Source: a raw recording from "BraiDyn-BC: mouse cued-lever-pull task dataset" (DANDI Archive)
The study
The collection links activity across the dorsal cortex to movement and to behavioural change as 25 water-restricted, head-fixed mice learn, over 15 sessions, to pull a lever with the right forelimb within 1 s of a tone and hold it for water.

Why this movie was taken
It is one excerpt of many, not chosen for its content: male VGluT1-Cre::Ai162 mouse VG1-GC#124, 104 days old, awake, training day 3. GCaMP6s in excitatory neurons reports population calcium through intact skull, not single cells. Left: blue-excited fluorescence, fixed contrast. Right: blue minus violet dF/F against each pixel's 25th percentile in the clip, -3.8% (black) to +16.4% (white); some blood-flow signal may remain on vessels. Olfactory bulbs top, visual cortex bottom, left hemisphere left. 199 frames, 0-59.4 s, about 0.3 s each (9 raw frames averaged), so faster events blur; spatial scale not recorded. Tones: 3.8, 13.5, 23.1, 39.3, 50.9, 57.2 s (successful pull); 46.2 s (pull too short); 33.0 s (missed). Water: 4.1, 14.0, 23.7, 40.3, 51.5, 57.9 s. Pulls outside tone trials: about 9.1, 16.2, 18.7, 28.3, 29.3, 34.6 s. Licking accompanies most pulls; a load sensor recorded body movement.

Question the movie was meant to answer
Does cortical activity change around tones, pulls, licking and water, where, and does it differ between rewarded, unrewarded and uncued events?

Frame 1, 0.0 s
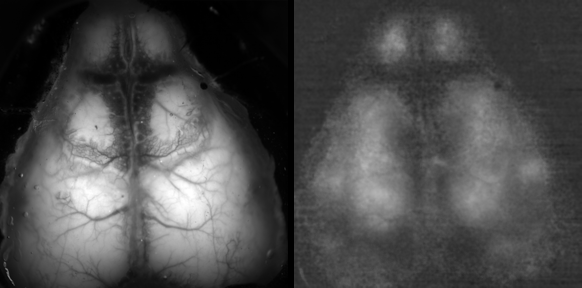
The dorsal cortex of an awake mouse is seen here through intact skull, with the olfactory bulbs in front, then frontal and motor areas, somatosensory cortex, and retrosplenial and visual cortex behind. VGluT1-Cre drives GCaMP6s in excitatory neurons; spiking and synaptic input open calcium channels, calcium binds the sensor, and fluorescence rises quickly and decays over hundreds of milliseconds. Each pixel pools many cell bodies and much neuropil, so the signal reports population activity. Vessels and the midline sinus absorb light and appear dark in the raw fluorescence. In other mouse work, pulling and licking engage motor and somatosensory cortex widely, often in both hemispheres; this recording asks whether tone, pull, lick and water do so here, on only the third training day.

Before the first tone at 3.8 s, the cortex is already moderately active. Calcium is above its low reference level in a roughly symmetrical band from frontal through sensorimotor cortex, strongest in its posterior part, with a smaller lateral patch clearer on the right. Both bulbs are raised too, perhaps through sniffing. Medial frontal, midline and much of posterior cortex stay lower. No listed pull explains this, so it probably reflects spontaneous activity, small movements or the tail of an earlier event.

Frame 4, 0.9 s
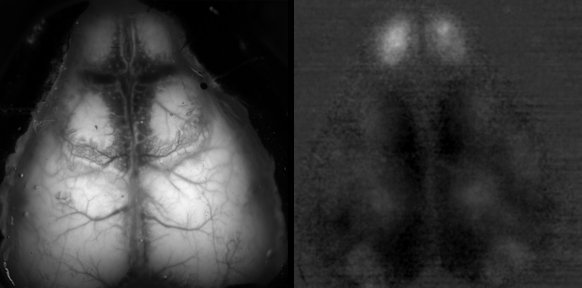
Excitatory activity across the dorsal cortex subsides together in both hemispheres, while the olfactory bulbs stay active. Between 0.3 and 0.9 s the frontal and sensorimotor band loses nearly all its calcium signal, and medial frontal cortex dips below its reference level. Two matching posterior patches, probably hindlimb/trunk somatosensory or neighbouring parietal cortex, fade last and are faint by 0.9 s, as are weaker patches in posterolateral visual cortex. A fall within about half a second fits a shared drop in firing followed by calcium clearance and GCaMP6s decay; blood-flow changes are usually slower. This supports the earlier idea of a tail from spontaneous activity or a small movement before the clip, though the frames cannot separate these.

The bulbs instead brighten by 0.3 s and hold, the left slightly stronger. Their independence argues against a whole-field artefact and suggests separate drive, perhaps sniffing. The cortex is now quiet, well before the first tone.

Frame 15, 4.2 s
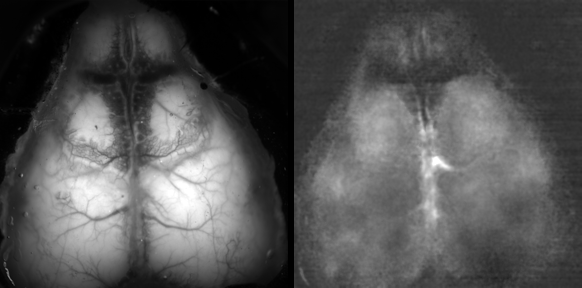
Excitatory cortex becomes active well before the tone, then widely active around the first rewarded pull. From 1.5 s, matching anterolateral frontal patches gain calcium signal in both hemispheres. By 3.6 s they extend backward and outward, probably into orofacial and forelimb sensorimotor cortex. Because this precedes the 3.8 s tone, it cannot be tone-evoked; with no lick or lever contact before 4.0 s and little body movement, licking itself is an unlikely cause, leaving small facial movement, posture or spontaneous preparation. Paired strips beside the midline, probably retrosplenial cortex, strengthen separately, peak at about 3.0-3.3 s and then weaken, while more lateral somatosensory cortex stays below reference. The bulbs fall from high to below reference, so their drive has lapsed.

By 4.2 s, after the tone and as pulling, licking and water begin, the signal rises across nearly all cortex, including the previously low areas. These events are too close together to separate. The brightest signal follows the midline sinus and a joining vein, suggesting tissue motion or uncorrected blood signal, so part of the diffuse rise may not be neuronal.

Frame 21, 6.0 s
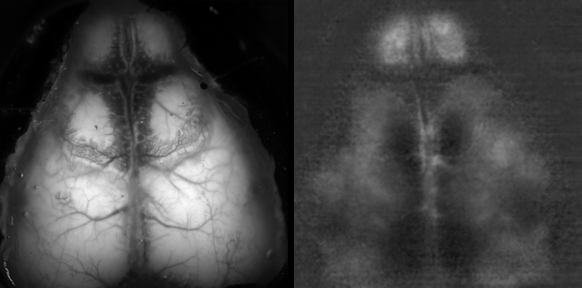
After water at 4.1 s, excitatory activity shifts from the diffuse cortical rise to a focal posterior sensorimotor response, then subsides. Probable hindlimb/trunk somatosensory or adjoining parietal cortex stands out first in the right hemisphere at 4.5 s; its weaker left partner follows by 4.8 s. Both are strong at 5.1 s, when the right response has also spread forward and outward, then fall from about 14 and 12% to 2-3% by 6.0 s, leaving a small right lateral patch at about 5%. The mouse still holds the lever and licks until about 6.5 s, so this population answers movement onset more than the hold or continued licking. A right-forelimb command should favour the left hemisphere, so the right bias points more to body feedback, perhaps posture or left-limb movement. Medial frontal cortex falls below reference meanwhile, and a right posterior visual patch appears briefly at about 5.1-5.4 s.

The bulbs climb from 4.5 s and stay high as cortex quiets, as they did at the start, possibly because sniffing resumes. Signal along the midline sinus lingers, consistent with a residual vascular component, whereas the focal patches' rapid rise and fall favours neuronal calcium.

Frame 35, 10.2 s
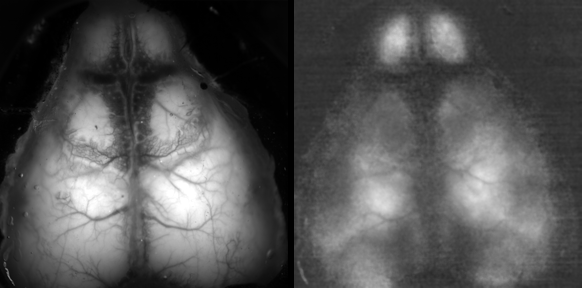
Excitatory cortex quiets, then repeats much of the earlier sequence around an uncued pull at about 9.1 s. By 8.1 s nearly all cortex is below reference, with only faint paired posterior sensorimotor patches. At 8.7 s, before the listed pull, matching medial frontal patches, probably secondary motor cortex, gain calcium signal along with weaker retrosplenial strips, suggesting preparation or an early movement. By 9.6 s activity is broad in both hemispheres. At 10.2 s it concentrates in probable hindlimb/trunk somatosensory or parietal cortex, again more extensive on the right, and visual patches rise too.

With no tone or water here, neither is required for this pattern, which weakens my earlier link to drinking; pulling, posture and possible licking remain candidates. The bulbs again dip beforehand and brighten afterward, perhaps as sniffing pauses and resumes. Midline sinus signal, present at 9.6 s, is gone by 10.2 s while the patches strengthen and vessels cross them as dark lines, favouring neuronal calcium there.

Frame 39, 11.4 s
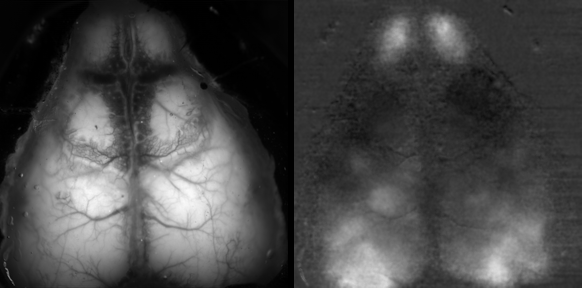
Excitatory activity moves backward after the uncued pull: frontal and sensorimotor cortex quiets while visual cortex becomes the most active region. The two hindlimb/trunk or parietal patches peak together at 10.5 s and at similar strength, but the right loses its signal sooner, and the left still holds about 5% at 11.4 s. The right bias around this pull therefore lies mainly in the probable forelimb area just in front, which is stronger on the right and already fading from 10.2 s. Anterolateral frontal cortex falls below reference by 11.1 s.

Visual and adjoining posterolateral areas rise sharply by 10.5 s. The right is strongest at 10.8-11.1 s and has dropped by about a third at 11.4 s, while the left holds steady at about 10%. With no tone or water here, this probably reflects movement- or arousal-linked input, changed visual input, or a spontaneous wave spreading through cortex; the frames cannot choose. Because neighbouring regions rise and fall in opposite directions, a shared blood-flow or whole-field artefact is unlikely.

The bulbs stay at the top of the measured range from 10.5 to 11.1 s, then lose half their signal by 11.4 s while visual cortex stays active, so their drive again looks separate.

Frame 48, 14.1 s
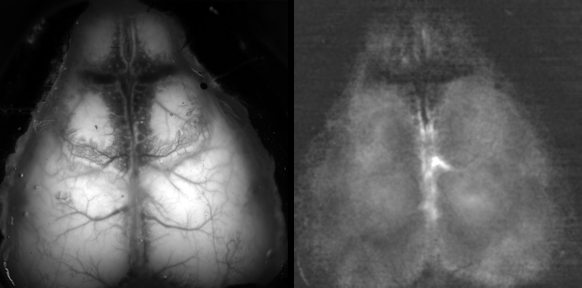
Excitatory activity lingers in visual cortex, then gives way to a second widespread response around the rewarded pull. From 12.0 to 12.6 s, visual and posterolateral areas stay active, with the left stronger at first; by 13.2 s the left has weakened and the right is broader. This uneven persistence suggests continuing local drive rather than decay of a single calcium transient.

The bulbs lose most of their signal by 12.0 s and are well below reference at 13.2 s. This dip precedes the 13.5 s tone, so the tone did not cause it.

Frontal cortex shows no strong build-up beforehand, unlike the first trial. By 13.8 s the signal rises diffusely in both hemispheres, as the lever pull and licking start at 13.9 s and probably before water at 14.0 s, favouring the tone, movement or arousal as its trigger. The right hindlimb/trunk or parietal patch, lowest at 13.5 s, still lags its surroundings at 13.8 s, then matches the left by 14.1 s, too early for drinking to be its likely cause. The sinus and joining vein brighten again, so motion or blood signal probably contributes to the diffuse rise.

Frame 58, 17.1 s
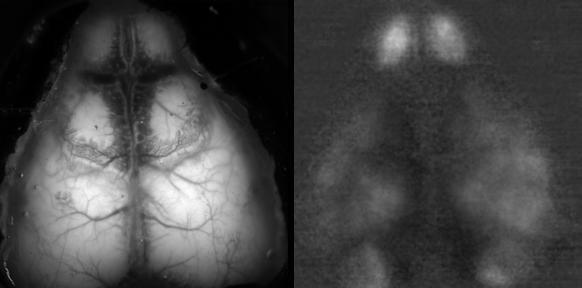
Excitatory sensorimotor cortex responds strongly on both sides after the rewarded pull and water, partly subsides, then rises again modestly around the uncued pull at about 16.2 s. At 14.7 s the paired hindlimb/trunk or parietal patches are about equally strong, so the earlier right lead is not a fixed feature. By 15.0 s the strongest right-sided activity lies farther forward and outward, probably in forelimb sensorimotor cortex, although the right limb pulls; feedback from both limbs, posture or licking could contribute. Medial frontal cortex stays lower, and visual cortex falls below reference by 15.6 s.

The second rise, at 16.2-16.5 s, also reaches lateral, possibly whisker or face, cortex. It comes without the sinus flare, favouring neuronal calcium. By 17.1 s sensorimotor signal fades while visual patches emerge, echoing the backward shift after the 9.1 s pull.

The bulbs climb from 14.7 s and stay high through the uncued pull, so a bulb dip does not accompany every pull.

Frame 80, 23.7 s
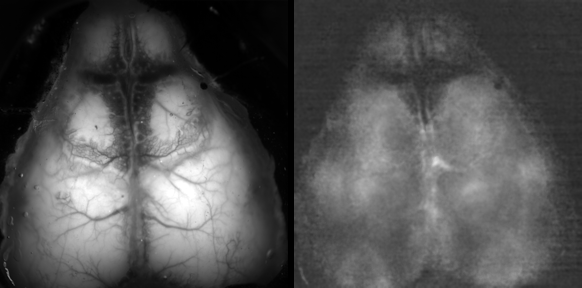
Excitatory cortex twice moves from a midline-weighted state into broad activation, first around the uncued pull at about 18.7 s and then in the rewarded trial. At 18.3 s, retrosplenial and medial frontal strips are active while lateral sensorimotor cortex and the bulbs are below reference. By 19.2 s activity is widespread in both hemispheres. By 20.4 s most cortex has fallen silent, medial areas most deeply, leaving a right visual patch, and the bulbs are bright again.

By 21.6 s the midline strips return with paired anterolateral frontal patches, which persist at 22.5 s as the strips weaken. Both precede the 23.1 s tone, as in the first trial, so waiting, posture or facial movement could drive them. Similar opposition between midline and sensorimotor networks is known in other mouse imaging.

At 23.7 s the broad response is too early to be mainly a reaction to water. The sinus flare accompanies both pulls, so that component probably tracks movement rather than reward.

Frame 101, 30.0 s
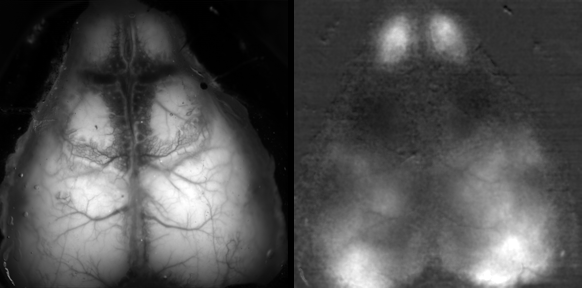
Excitatory cortex gives a strong bilateral sensorimotor response after the rewarded pull and water, then activity shifts backward before two uncued pulls. By 24.6 s, the paired hindlimb/trunk or parietal areas peak within a broad sensorimotor band; by 25.8 s this has faded, leaving a right patch farther forward, probably forelimb cortex. The bulbs dip briefly at 24.3 s, soon after water, then brighten.

Visual patches emerge by 27.0 s and strengthen by 27.9 s, as anterolateral frontal cortex falls below reference. They precede the pull at about 28.3 s, so that pull did not start them; arousal, changed visual input or spontaneous activity could. At 28.5-28.8 s sensorimotor cortex rises again, right-weighted, with little frontal recruitment. By 30.0 s, after the 29.3 s pull, visual and posterolateral cortex dominate, most extensively on the right.

The sinus flares for only one frame, at 28.5 s, with the 28.3 s pull and lick. It is absent around the 29.3 s pull, made without a detected lick, so it marks the start of a movement or licking bout rather than every lever pull. The bulbs sink from about 10% to 2% just before the 28.3 s pull, then climb and are already high at 29.3 s, so pulls need no bulb dip.

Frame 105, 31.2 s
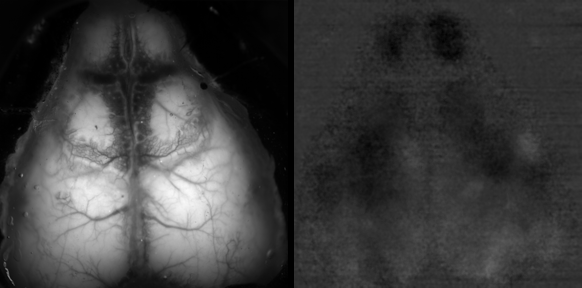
Excitatory cortex quiets almost everywhere after the two uncued pulls, and the olfactory bulbs shut down with it. Visual and posterolateral areas lose most of their calcium signal between 30.0 and 30.9 s, with the right outlasting the left. This roughly one-second fall fits a drop in firing followed by GCaMP6s decay. A small right lateral patch, probably whisker or face somatosensory cortex, instead stands out by 30.3 s, holds at 30.6 s and then fades. Its separate timing suggests brief local input, perhaps from a facial movement, with no clear left counterpart.

The bulbs dim from 30.3 s and are below reference by 30.9 s, with no tone or listed pull, so a change in sniffing remains the likelier cause.

The low zone also moves backward, from anterolateral frontal cortex at 30.6 s to lateral sensorimotor cortex at 31.2 s, while medial cortex recovers slightly. This may be the start of the midline-weighted state seen earlier, now about 2 s before the missed tone.

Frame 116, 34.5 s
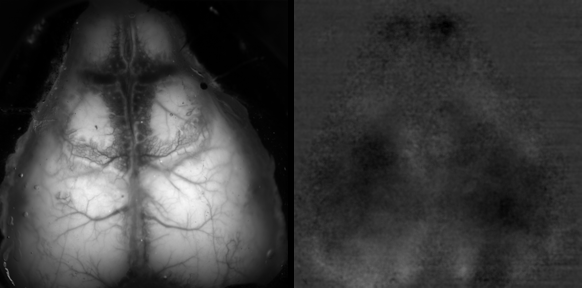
The missed tone meets a midline-weighted cortex and evokes only a modest response, without the broad activation of the rewarded trials. Brief visual patches at 31.8 s give way by 32.4 s to retrosplenial strips and weak anterolateral frontal patches, with lateral sensorimotor cortex deeply below reference, confirming the state suspected in my last note. By 33.0 s the strips fade and visual cortex also falls silent. Low engagement could explain the miss, but similar midline states preceded successful pulls.

At 33.3 s, just after the tone, paired medial frontal patches, probably secondary motor cortex, gain calcium; by 33.9 s activity has shifted to anterolateral frontal cortex on both sides, then fades. A faint right far-lateral posterior patch lies near where auditory cortex should be, but it already stands out at 32.7 s, before the tone, so it cannot simply be an auditory response. With no lick, no pull, little body movement, no strong hindlimb/parietal recruitment and no sinus flare, this single trial suggests the larger responses depend mainly on movement.

By 34.5 s visual edges recover and the bulbs partly recover, just before the uncued pull at about 34.6 s.

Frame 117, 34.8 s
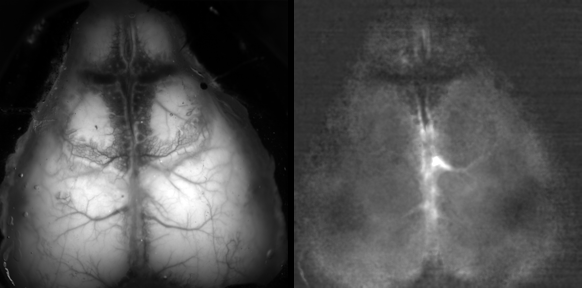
The uncued pull at about 34.6 s brings a rapid, widespread signal rise, opposite to the modest response to the missed tone moments earlier. Within 0.3 s, medial, frontal and posterior cortex rise together in both hemispheres and the bulbs recover, while two lateral, probably somatosensory, zones remain relatively low. Hindlimb/parietal cortex shows no strong focal patch yet, only a faint right-sided rise.

The strongest signal outlines the midline sinus and its right joining vein, with fine branches visible. Blood supply changes driven by neuronal activity usually take about a second to develop, and the brain surface shows no measurable sideways shift (less than a tenth of a pixel). This abrupt vascular flare therefore more likely reflects a pressure-driven change in venous blood during bodily effort, or slight vertical movement. Part of the diffuse rise may share that origin; excitatory firing probably contributes, but cannot be separated here.

The flare recurs without water or a new tone, here as the pull and the first lick begin together, supporting a link to the onset of movement rather than reward, although not every pull produces it.

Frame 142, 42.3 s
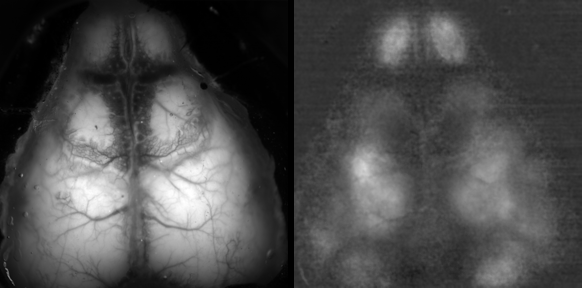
Excitatory cortex responds after both the uncued pull and the next rewarded trial, but with opposite hemispheric weighting. At 36.0 s, after the 34.6 s pull, sensorimotor and visual cortex are active, more strongly on the right, and the bulbs are bright. By 37.2 s most activity has subsided, and right posterior medial cortex is deeply below reference.

At 38.4 s, paired medial frontal and lateral sensorimotor areas are modestly active while the bulbs are below reference; by 39.3 s lateral activity has faded and medial frontal and retrosplenial strips remain, the midline-weighted state again preceding the tone. At 39.6 s, with the first licks and before the lever moves at 40.2 s, anterolateral frontal cortex rises and the sinus flare returns; by 39.9 s the rise is broad. This response and flare therefore start with licking, the tone or body movement, before the pull or water.

After water, the left hindlimb/parietal area and probable forelimb cortex just in front dominate at 41.1 s. The left forelimb focus stays bright at 42.3 s, as the bulbs, after a brief dip at 40.8 s, and right visual cortex strengthen. Left weighting suits right-forelimb use, but earlier trials differed. The lever is released by 40.7 s, whereas licking lasts until 42.0 s, so the persistence suits licking, posture or limb feedback better than the pull command.

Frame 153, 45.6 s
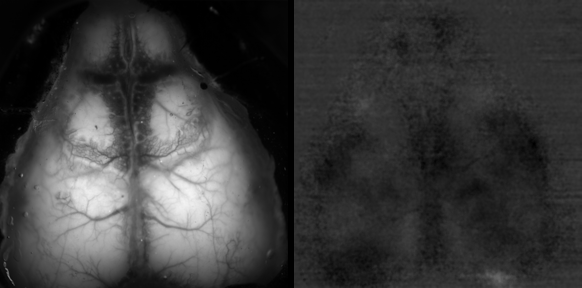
Excitatory cortex stays active for about 4 s after water, then shuts down on both sides together with the bulbs, just before the 46.2 s tone. By 42.9 s, hindlimb/parietal and visual areas strengthen bilaterally. The left forelimb focus then fades while a right one stands out by 43.5 s, so the left weighting was passing and is poor evidence for a right-limb command. The last detected lick was at 42.0 s and no pull follows, so neither lapping nor the lever explains this late activity; posture, chewing or swallowing movements, or arousal could.

By 43.8-44.4 s, activity runs outward along matching posterolateral bands, around a quieter lateral zone, perhaps whisker cortex, as anterolateral frontal cortex falls below reference. This repeats the earlier backward shift, now after reward.

Most of the remaining signal is lost between 44.4 and 45.0 s, fitting a shared drop in firing and GCaMP6s decay; the bulbs' simultaneous fall suggests a common change in behavioural state, perhaps including sniffing. At 45.6 s lateral sensorimotor cortex is low, with faint anterolateral frontal and retrosplenial signal and a small right visual remnant, resembling the state before earlier tones.

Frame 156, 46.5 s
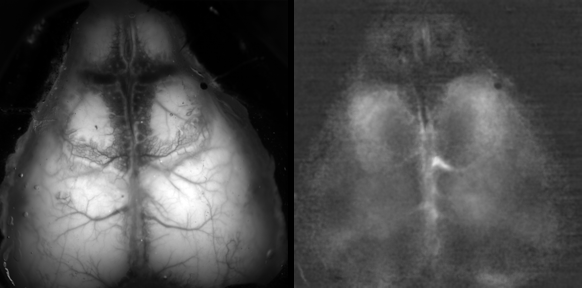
Excitatory neurons in anterolateral frontal cortex become active on both sides just before the tone, and a widespread response follows in the trial whose pull was too short. By 45.9 s the paired patches rise clearly while the bulbs and right lateral sensorimotor cortex are still below reference. They spread by 46.2 s, with a tail running backward on the left. This activity starts before the 46.2 s tone and before the first lick and pull at 46.4 s, so it probably reflects preparation or small facial movement rather than licking itself; in other mice, anterolateral motor cortex is needed to plan and start directional licking [PMC10620095].

By 46.5 s calcium signal rises across most of cortex and the bulbs recover. The strongest frontal signal arcs around less active, more medial motor cortex, a pattern unlike that of a vessel, which favours neuronal firing. Right hindlimb/parietal cortex rises only weakly so far.

The sinus and its joining vein flare again, so a short, unrewarded pull is accompanied by the same probable movement-linked signal. The early response therefore resembles that of successful trials; any difference due to missing water must come later.

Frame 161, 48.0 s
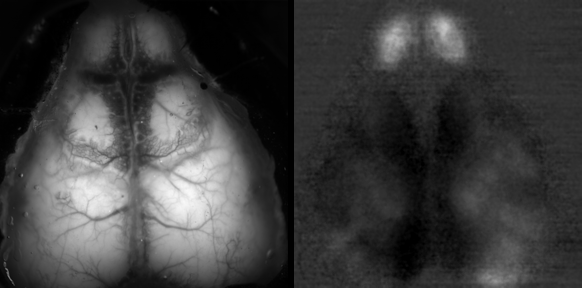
Without water, excitatory cortex still runs the familiar frontal-to-posterior sequence after the too-short pull, but the response is modest and ends early. Frontal activity spreads into hindlimb/parietal cortex, right first at 46.8 s and both sides by 47.1 s, then into posterolateral and visual areas by 47.4 s. The sinus flare has gone by 47.4 s while these patches hold, favouring neuronal calcium there.

By 47.7 s, about 1.5 s after the tone, frontal cortex has fallen silent; by 48.0 s medial frontal and retrosplenial areas are deeply below reference, leaving weak right hindlimb/parietal and stronger right visual activity. Sensorimotor signal stays above 5% for only about 0.9 s. The rewarded pull at 40.2 s was equally short, about 0.5 s, yet its response lasted over 4 s, so brief holding alone does not explain the early end. Licking lasted 2.4 s there and 0.4 s here, so drinking and the licking and body movement around it probably prolong it; in other mice, licking bouts come with hindlimb, whisker and facial movement [PMC7332290]. This remains one unrewarded pull.

The bulbs brighten sharply from 47.1 s and stay high as cortex quiets, so their rebound needs no reward; resumed sniffing remains plausible.

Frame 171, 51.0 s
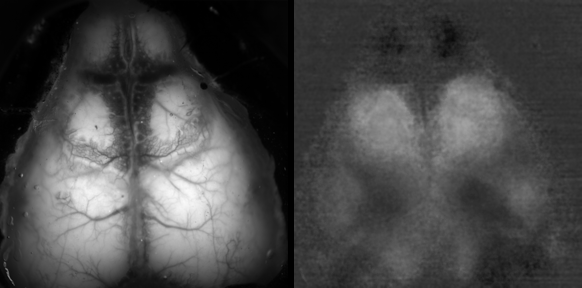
Excitatory activity settles into anterolateral frontal cortex after the unrewarded pull, then expands abruptly across frontal cortex around the next tone. By 48.6 s paired anterolateral patches stand out while nearly all cortex behind them is below reference. They persist unevenly to 50.4 s with no tone, pull or detected lick after 46.8 s, so continued licking is unlikely; facial movement without spout contact, or preparation, could drive them. From 50.1 s, matching far-lateral patches, probably face or whisker somatosensory cortex, join them, favouring orofacial movement, while posterior medial cortex, especially on the right, stays deeply quiet.

By 51.0 s, just after the 50.9 s tone and before licking and the pull begin at 51.2-51.4 s, calcium rises strongly through both medial and lateral frontal cortex, and more weakly in retrosplenial and visual areas; hindlimb/parietal cortex remains relatively low. The midline sinus shows no strong flare, favouring neuronal firing. Tone response, movement preparation or both are plausible, since medial frontal cortex also rose after the missed tone and before the 9.1 s uncued pull.

The bulbs lose most signal by 48.6 s, recover weakly at 49.2-49.8 s and fall below reference by 50.7 s.

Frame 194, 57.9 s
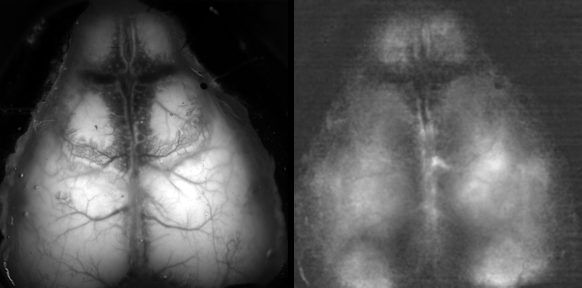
Excitatory cortex completes one rewarded frontal-to-posterior sequence, then meets the next tone in a different state. By 52.2 s, after water at 51.5 s, paired hindlimb/parietal areas are strong, the left forelimb side more so, while medial frontal cortex has quieted. By 53.4 s activity weakens to right-weighted sensorimotor cortex and visual patches, and the bulbs, after a brief dip at 52.2 s, are bright. The sinus flare, weak at 51.0 s, is strongest at 51.3 s as licking and the pull begin, before water, so frontal firing preceded it by only about 0.3 s.

After a near-silent 54.6 s, lateral frontal/sensorimotor cortex, probably orofacial, falls deeply below reference on both sides, perhaps because licking stopped at 53.3 s. Visual cortex strengthens, and by 56.7 s the right hindlimb/parietal area joins it, before the 57.2 s tone; posture, arousal or spontaneous input could drive this.

From 57.6 s, with licking from 57.5 s and the pull at 57.8 s, the flare returns and activity spreads; by 57.9 s, as water arrives, sensorimotor activity is broad and right-weighted. This successful pull therefore needed no preceding anterolateral frontal or midline state. The bulbs had sunk to reference by 55.8 s but not below it, so the earlier deep pre-tone dip is not required either.

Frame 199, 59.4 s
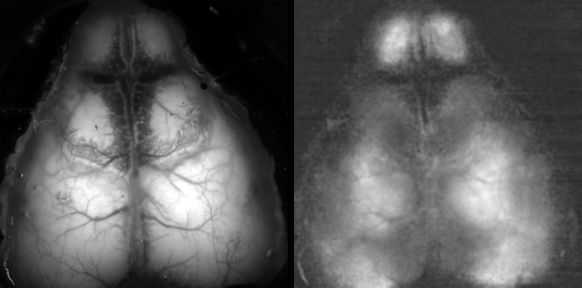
Excitatory sensorimotor cortex gives its strong post-pull response after water at 57.9 s, while the mouse still holds the lever and licks, right hemisphere first. Probable right forelimb cortex leads at 58.2 s, and the hindlimb/parietal area behind it joins by 58.5 s. The left side lags slightly and is strongest at about 58.8 s, though the right exceeds the measured range then, so the exact delay is uncertain; both fade a little by 59.4 s but remain active. This order fits successive body feedback from holding, posture or drinking better than a right-limb command. Medial motor cortex stays relatively quiet, and visual cortex is strongly active too, so the response is regional.

The sinus flare weakens from 58.5 s as the patches strengthen and is nearly gone by 59.4 s, with vessels crossing the patches as dark lines; this again favours neuronal calcium there.

The bulbs dim briefly at 58.5 s, then rebound sharply. Similar short dips followed the drops at 23.7, 40.3 and 51.5 s by about half a second, separate from the slower pre-tone lows; a pause in sniffing while swallowing could explain them. Across this clip, the large sensorimotor responses follow the start of licking and pulling, cued or not, more consistently than tone or reward alone.

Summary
Excitatory neurons across the dorsal cortex, reported as pooled calcium through GCaMP6s, alternated between quiet periods and brief, mostly bilateral regional sequences. The cortex began moderately active (0.0 s) and quieted by 0.9 s. Before several tones, anterolateral frontal or midline areas were active while lateral sensorimotor cortex was low (about 3.6, 21.6, 32.4 and 45.9 s). As each bout of licking and pulling began, activity became broad within about 0.3-0.6 s (4.2, 9.3, 13.8, 23.4, 34.8, 39.9, 46.5, 51.3 s), once before the lever had moved (39.9 s; pull at 40.2 s). It then concentrated in probable forelimb and hindlimb/parietal cortex (5.1, 14.7, 24.6, 41.1, 52.2, 58.8 s). It often moved on into visual and posterolateral cortex while frontal areas fell silent (11.4, 30.0, 44.4 s), before a near-global shutdown (31.2, 45.6 s). Such falls fit reduced firing followed by calcium clearance and sensor decay. The olfactory bulbs tended to follow sensorimotor cortex by 0.3-0.6 s, but not rigidly, and the last frame (59.4 s) catches sensorimotor cortex still active after reward.

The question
Partly answered. Activity changes around licking and pulls in frontal, sensorimotor and then often visual cortex, in both hemispheres. Uncued pulls recruit much of the rewarded pattern (9.6-11.4, 34.8-36.0 s), although some are weaker (16.2, 28.8 s). The missed tone, with no lick or pull, evokes only modest frontal activity (33.3-33.9 s), so large responses follow movement more than tone. The short, unrewarded pull starts similarly (46.5 s) but sensorimotor signal stays above 5% for only about 0.9 s, against 1.8-4.8 s in the five rewarded trials that finish within the clip and 0.9-2.1 s after uncued pulls. An equally short rewarded pull with longer licking (40.2 s) gave the longest response, so licking and drinking prolong it more than holding the lever. There is only one miss and one short pull, and tone, lick, pull and water nearly coincide. A signal along the midline sinus, probably venous blood or vertical movement since no sideways shift was measurable, contaminates most early rises; it marks the start of licking or movement, in another session of this mouse even when licking began before the pull.

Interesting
1. The olfactory bulbs usually follow sensorimotor cortex by 0.3-0.6 s, yet can stay bright with frontal cortex silent (11.4 s), sink below reference before several tones (3.3, 13.2, 31.2 s), and dip briefly about half a second after four of six water drops (24.3, 40.8, 52.2, 58.5 s). In other work, mitral and tufted cells express VGluT1, and bulb output neurons lock to the sniff cycle [PMC7378796], so sniffing linked to movement, with pauses for swallowing, could explain this. The coupling is clear; the cause is a guess. Record respiration, and block nasal airflow.

2. Visual and posterolateral activity often follows sensorimotor activity as frontal cortex falls below reference, with or without reward (11.4, 30.0, 44.4 s), although it can also start first (27.9 s). It could reflect arousal, visual input or a travelling cortical state. The sequence is fairly secure, its cause uncertain. Track pupil and face, repeat in darkness, and compare with spontaneous sequences.

3. Sensorimotor responses to right-forelimb pulls are often stronger or earlier in the right hemisphere (5.1, 36.0, 58.2 s), but left-weighted at 41.1 and 51.9 s. Left-limb bracing or posture could contribute; confidence is low to moderate. Film both limbs, map limb areas by stimulation, and switch the pulling limb.

